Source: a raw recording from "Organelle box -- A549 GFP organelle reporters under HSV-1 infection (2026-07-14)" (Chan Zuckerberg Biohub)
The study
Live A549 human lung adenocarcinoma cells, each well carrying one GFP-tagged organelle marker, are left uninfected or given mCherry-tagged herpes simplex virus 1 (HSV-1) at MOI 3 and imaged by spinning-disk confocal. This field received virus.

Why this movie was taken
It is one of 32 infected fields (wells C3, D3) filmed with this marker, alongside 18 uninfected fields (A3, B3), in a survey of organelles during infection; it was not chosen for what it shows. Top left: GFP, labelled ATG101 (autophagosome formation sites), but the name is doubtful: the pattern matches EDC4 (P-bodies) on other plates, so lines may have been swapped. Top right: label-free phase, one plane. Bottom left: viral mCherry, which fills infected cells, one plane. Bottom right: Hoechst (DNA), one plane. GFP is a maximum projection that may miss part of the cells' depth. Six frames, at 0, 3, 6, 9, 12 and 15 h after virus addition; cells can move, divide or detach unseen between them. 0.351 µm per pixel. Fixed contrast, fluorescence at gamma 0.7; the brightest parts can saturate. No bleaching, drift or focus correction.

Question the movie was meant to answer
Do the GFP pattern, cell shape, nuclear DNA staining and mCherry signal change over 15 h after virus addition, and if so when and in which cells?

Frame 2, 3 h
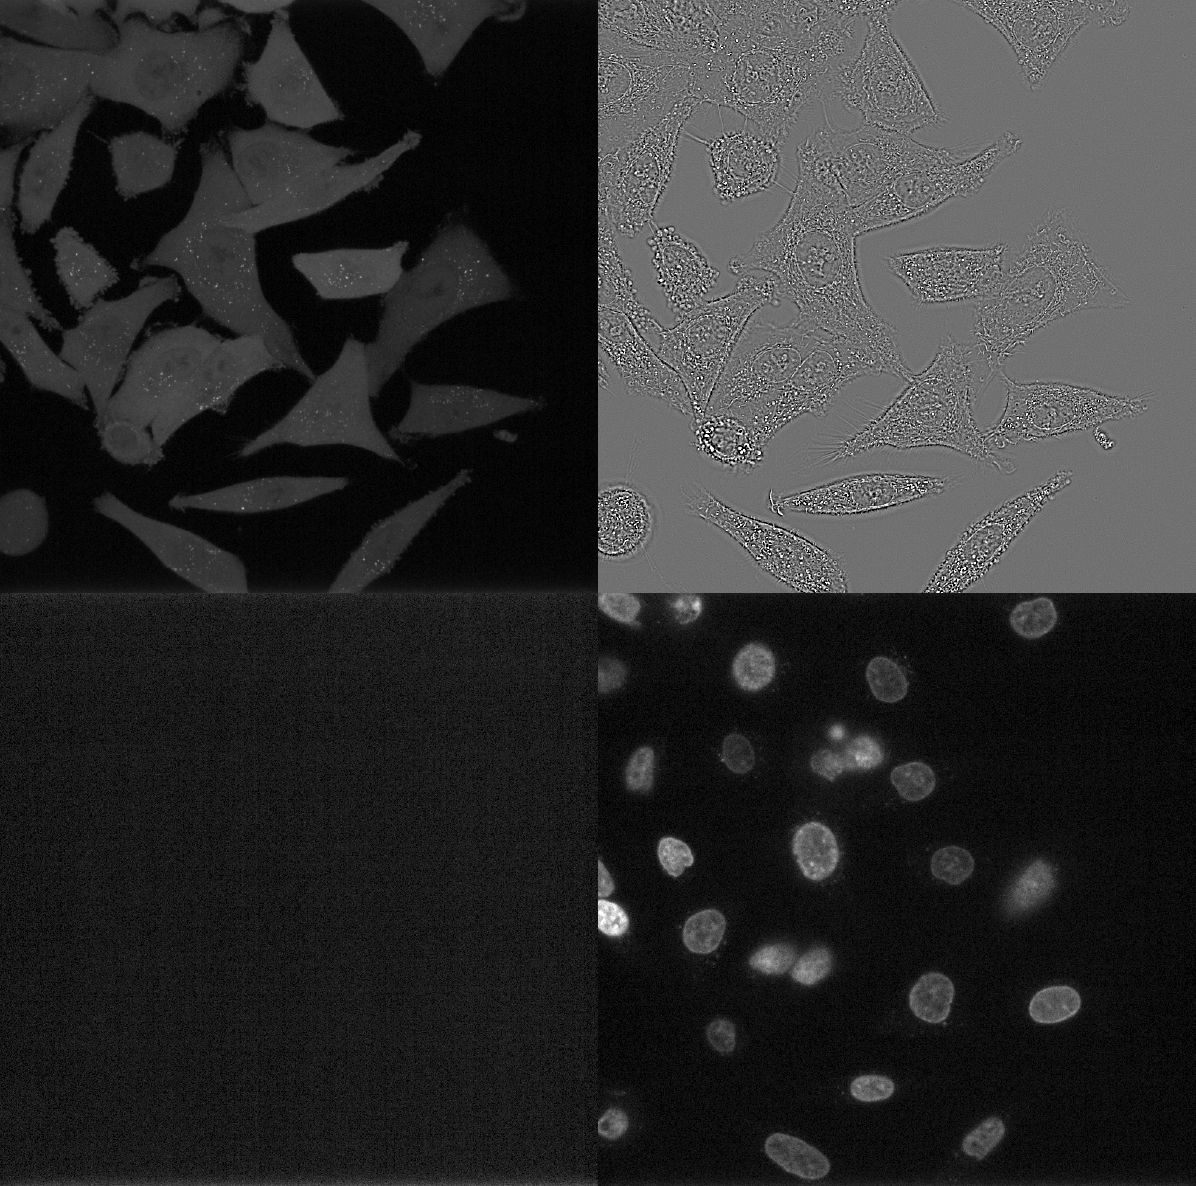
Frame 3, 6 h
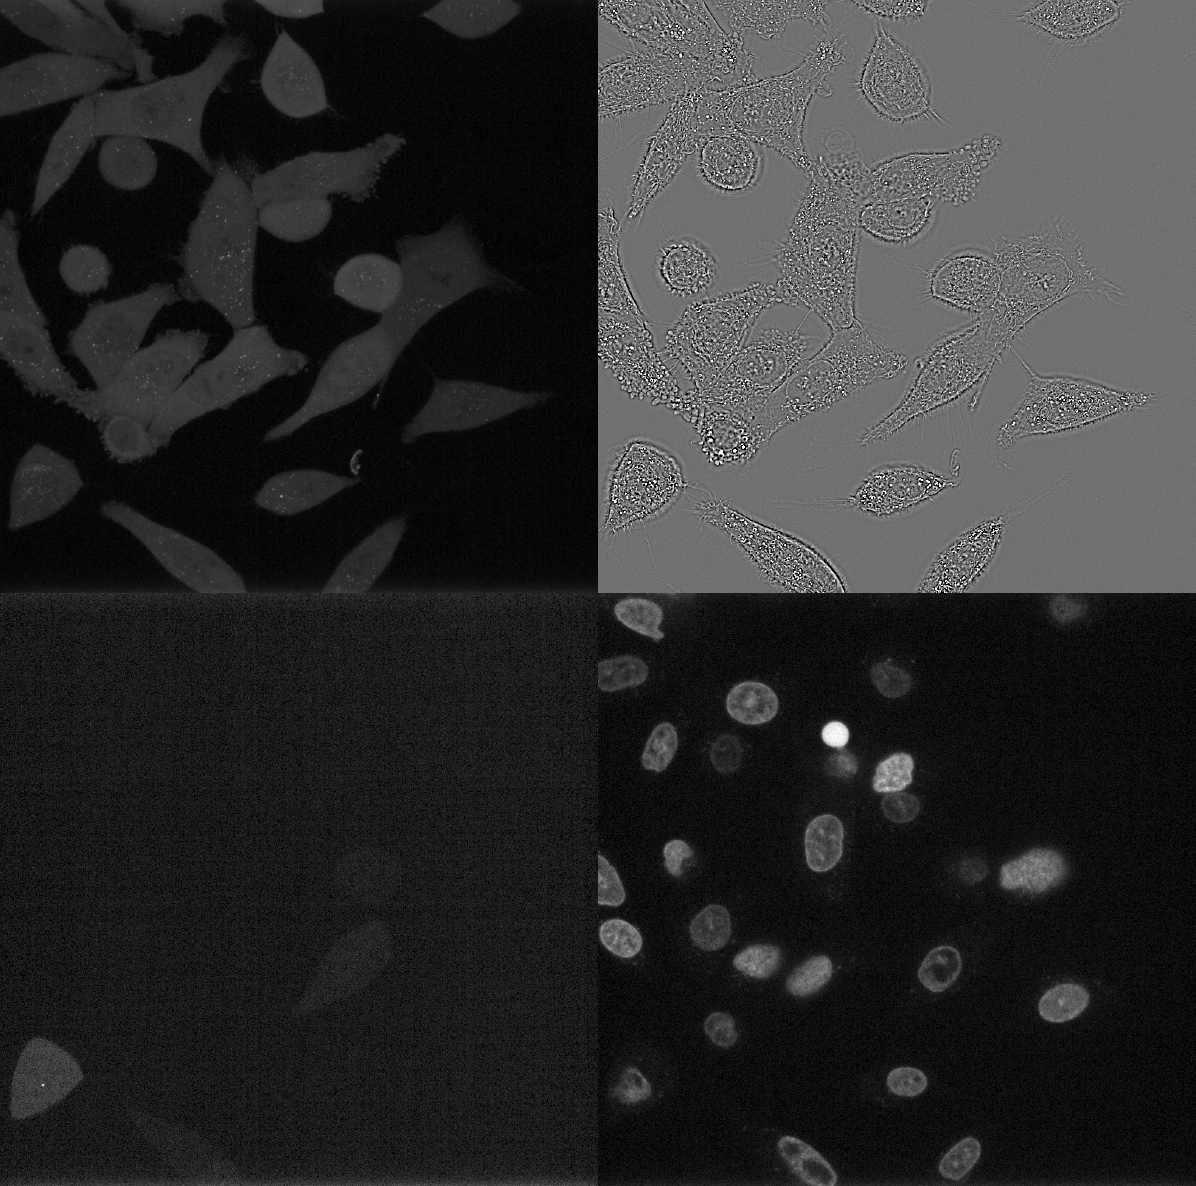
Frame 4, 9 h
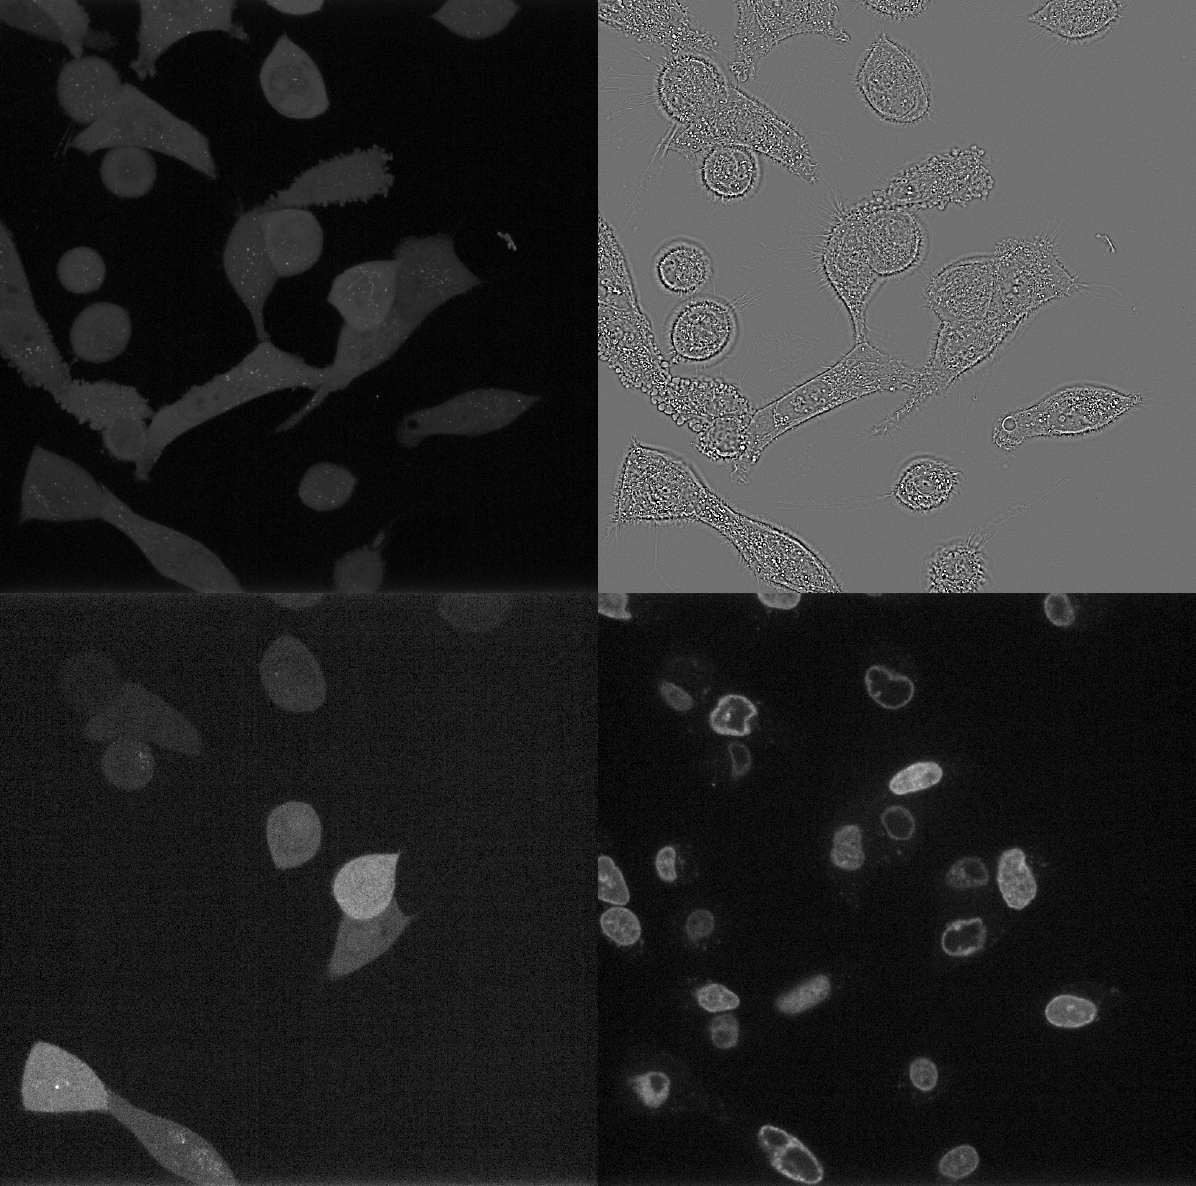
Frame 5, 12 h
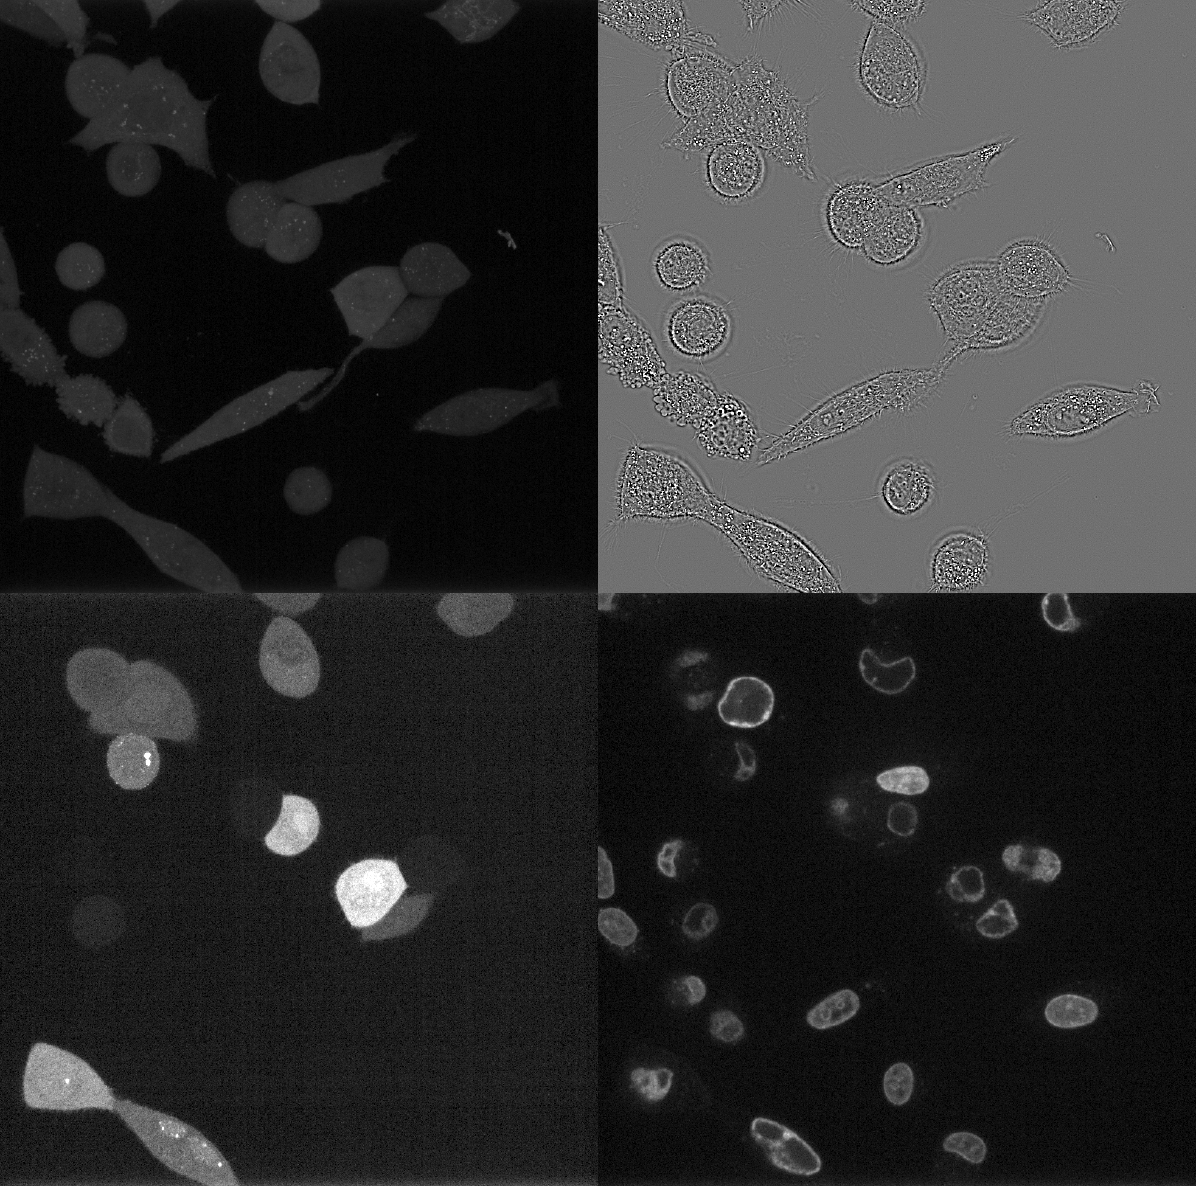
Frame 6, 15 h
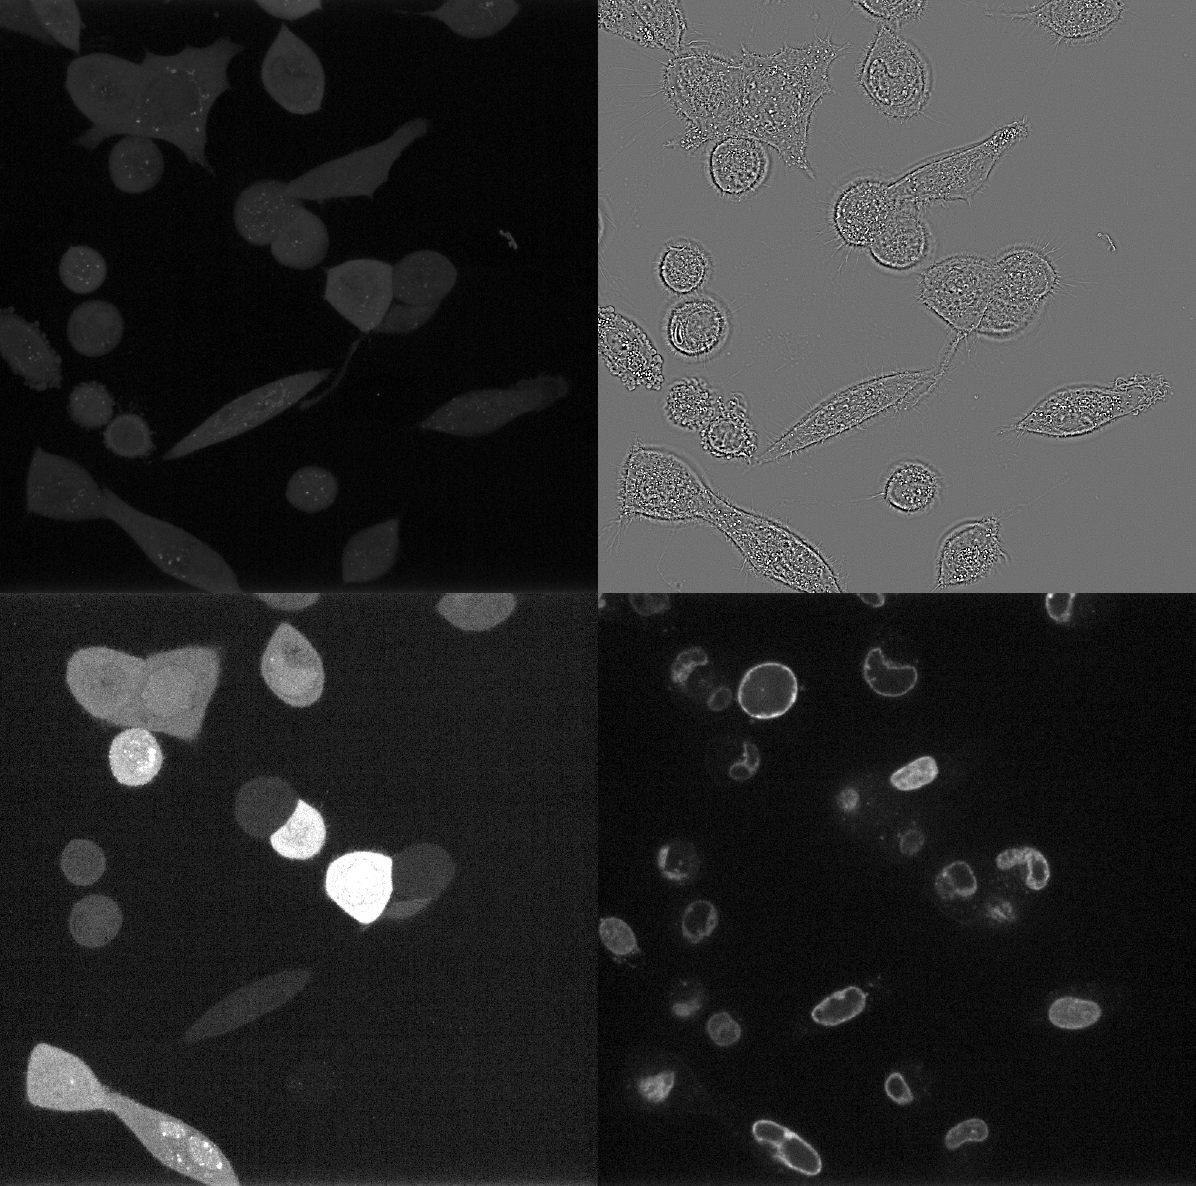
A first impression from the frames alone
GFP-tagged protein passes through a transient stage of branching strands in infected cells, at a different time in each cell. Seen: a protein that starts as discrete puncta forms fine strands or a network in at least four infected cells. Where a cell is followed further, the strands give way to dots, a clump or a short curved piece by a later frame. In the spindle, strands appear in the same 3 h interval as the first faint mCherry; in the lower-left cell they coincide with strong early expression. The notes report similar strands in two other infected fields and none in uninfected ones. Established: HSV-1 degrades mRNA, remodels membranes and microtubules, and counters autophagy. Inference: the tagged protein is recruited to membranes or cytoskeleton, or its condensates change form, during a limited stage of infection. Neither P-bodies nor ATG101 sites would be expected to look like this.

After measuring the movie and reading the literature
Brief threads of a tagged protein during herpes
In all four fields examined that received herpes simplex virus, and in neither of two uninfected fields, some cells briefly show a green-tagged protein as a branching network of threads instead of only small dots, in most followed cells when viral protein first appears, although three of eleven never clearly made it.

What cannot be tested here comes first: there is no membrane or cytoskeleton marker, z-stack, untagged infected control or proof of the line's identity. The structure and its cause are therefore inference.

What is seen is solid. The tagged protein starts as small cytoplasmic dots over a diffuse pool. In 4 of 4 named cells it forms branched threads, at 6-9, 9, 12 and 15 h. It recurs in 3 of 3 other infected movies, from both infected wells, and not clearly in 2 of 2 uninfected movies. In shuffled tiles scored blind, clear threads were in 20 of 72 infected and 0 of 40 uninfected detector-picked tiles, and 12 of 300 and 0 of 186 randomly sampled ones; adding doubtful tiles gives 22 and 1. Tiles repeat cells, and there are only two uninfected fields (4/4 versus 0/2), so these numbers are indicative. Two automatic detectors did not separate the groups, because crowded dots in uninfected cells also form long objects; a length measure failed in two of the named cells.

Timing only partly supports the first reader. Of 11 hand-tracked thread cells, 6 show threads at their first clear mCherry frame, 2 later, and 3 have no clear mCherry. Two of those 3 stay negative to 18 h with near-normal nuclei. So threads belong to infected wells, but not demonstrably to infected cells only. Of 8 cells followed afterwards, 4 have lost the threads by the next frame, 2 keep a remnant or clump, 1 shows them twice and 1 is doubtful. With 3 h spacing a single sighting means less than 6 h. Compact clumps occurred in 16 of 300 infected and 0 of 186 uninfected tiles, all mCherry-positive, a category added during scoring.

Could the processing produce this? Maximum projection can overlay dots or folds, and more so in rounded, taller infected cells; resizing and gamma can join close dots. Smooth branched rings and the absence of threads in many rounded cells argue against it, but only the stacks can exclude it. mCherry has no matching lines, though it is a single plane.

Rings and juxtanuclear patches suggest brief recruitment to membrane (about 0.6). The nearest opened paper, PMC9417302, reports HSV-1-stimulated LC3 lipidation and ERGIC as a membrane source. Golgi can be LC3-coated without ULK, and HSV-1 elongates perinuclear mitochondria. Left as new is the transient network itself. Nuclear GFP argues weakly against EDC4.

The record has no paper and no mention. Next: identify the line, inspect z-stacks, add Golgi and mitochondrial markers at minutes spacing, and score the remaining 28 infected and 16 uninfected fields.

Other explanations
All mechanism rivals are untested for want of markers.
1. Golgi/ERGIC-type membrane (STING-driven or Golgi-damage LC3 lipidation, or ULK complex). For: perinuclear ribbons and rings; HSV-1 stimulates LC3 lipidation. Against: identity unknown; Golgi-LC3 lipidation did not need FIP200/ULK in one system, which fits LC3 rather than ATG101. About 0.35.
2. Elongated perinuclear mitochondria, known in HSV-1. For: thin branched threads. Against: elongation there lasts from 4 to 12 h, while most strands here are gone by the next frame (though recruitment alone could be brief). About 0.15.
3. ER, endosomal tubules or other membrane. About 0.1.
4. Microtubules or vimentin. For: a few long thin lines. Against: knobbly rings and patches. About 0.15.
5. P-body condensates changing shape. For: dots before, dots or clumps after. Against: 10-20 µm branched networks. About 0.1.
6. Artefact of projection, folds, bleed-through or autofluorescence. Infected cells round up and are taller, so a maximum projection can overlay more dots; one uninfected tile was doubtful and automatic detectors found long 'objects' among uninfected dots. Against: smooth branched lines are seen at 1-2 pixel width, many rounded cells lack them, and mCherry has no matching lines, though mCherry is one plane. About 0.1.
7. Stress, handling or low density in infected wells rather than infection. The 3 mCherry-negative cells keep this open. About 0.1 as whole cause (this concerns cause, so it overlaps 1-5).

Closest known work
Nearest opened: PMC9417302 (passages): HSV-1 stimulates LC3 lipidation; STING goes to ERGIC/Golgi and ERGIC supplies membrane for LC3. Same: autophagy protein and membrane after HSV-1. Differs: protein, cells, and no thread stage in the passages read. Left as new: a transient branched network of this tagged protein in single cells, roughly aligned to first viral reporter.
PMC12294389 (opened): GFP-LC3B forms cytoplasmic puncta in HSV-1-infected HOG cells. Differs: puncta only in passages read, no single-cell time course.
PMC11535212 (opened): Golgi-LC3 lipidation under Golgi stress without FIP200/ULK. Same: cytosolic ATG protein on a juxtanuclear network. Differs: no virus.
PMC11045090 (opened): HSV-1 makes mitochondria thin, elongated and perinuclear. Same: layout. Differs: mitochondria themselves; lasting.
PMC13585023 (opened): mitochondrial changes and mitophagy evasion in HSV-1. Differs: no matching transient network in passages read.
PMC5572415 (abstract only): HSV-1 perturbs Golgi in neurons.
PMC9987799, PMC13586276 (abstracts only): EDC4 in P-bodies; no HSV-1 strands.

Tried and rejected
Ridge/object detector and line-opening detector: fired as much or more on crowded dots in uninfected cells (longest object 301 px, B3_7), so they do not support the group difference; blind visual scoring replaced them. Longest-object length fails in the main right and top-right cells. My first statement that productive cells show strands in the first or second mCherry frame was wrong for the top-right cell and is replaced by 6 of 11; 'about 3 h or less' is replaced by under 6 h. mCherry bleed-through: no matching lines, but one plane only. Ordered progression from strands to clumps: seen in 2 of 8 followed cells, so not claimed as a rule. Searches on EDC4/P-bodies, ATG13/ULK/ATG101, LC3 tubules and filamentous P-bodies with HSV-1 found no match; they cover openly licensed titles and abstracts only.

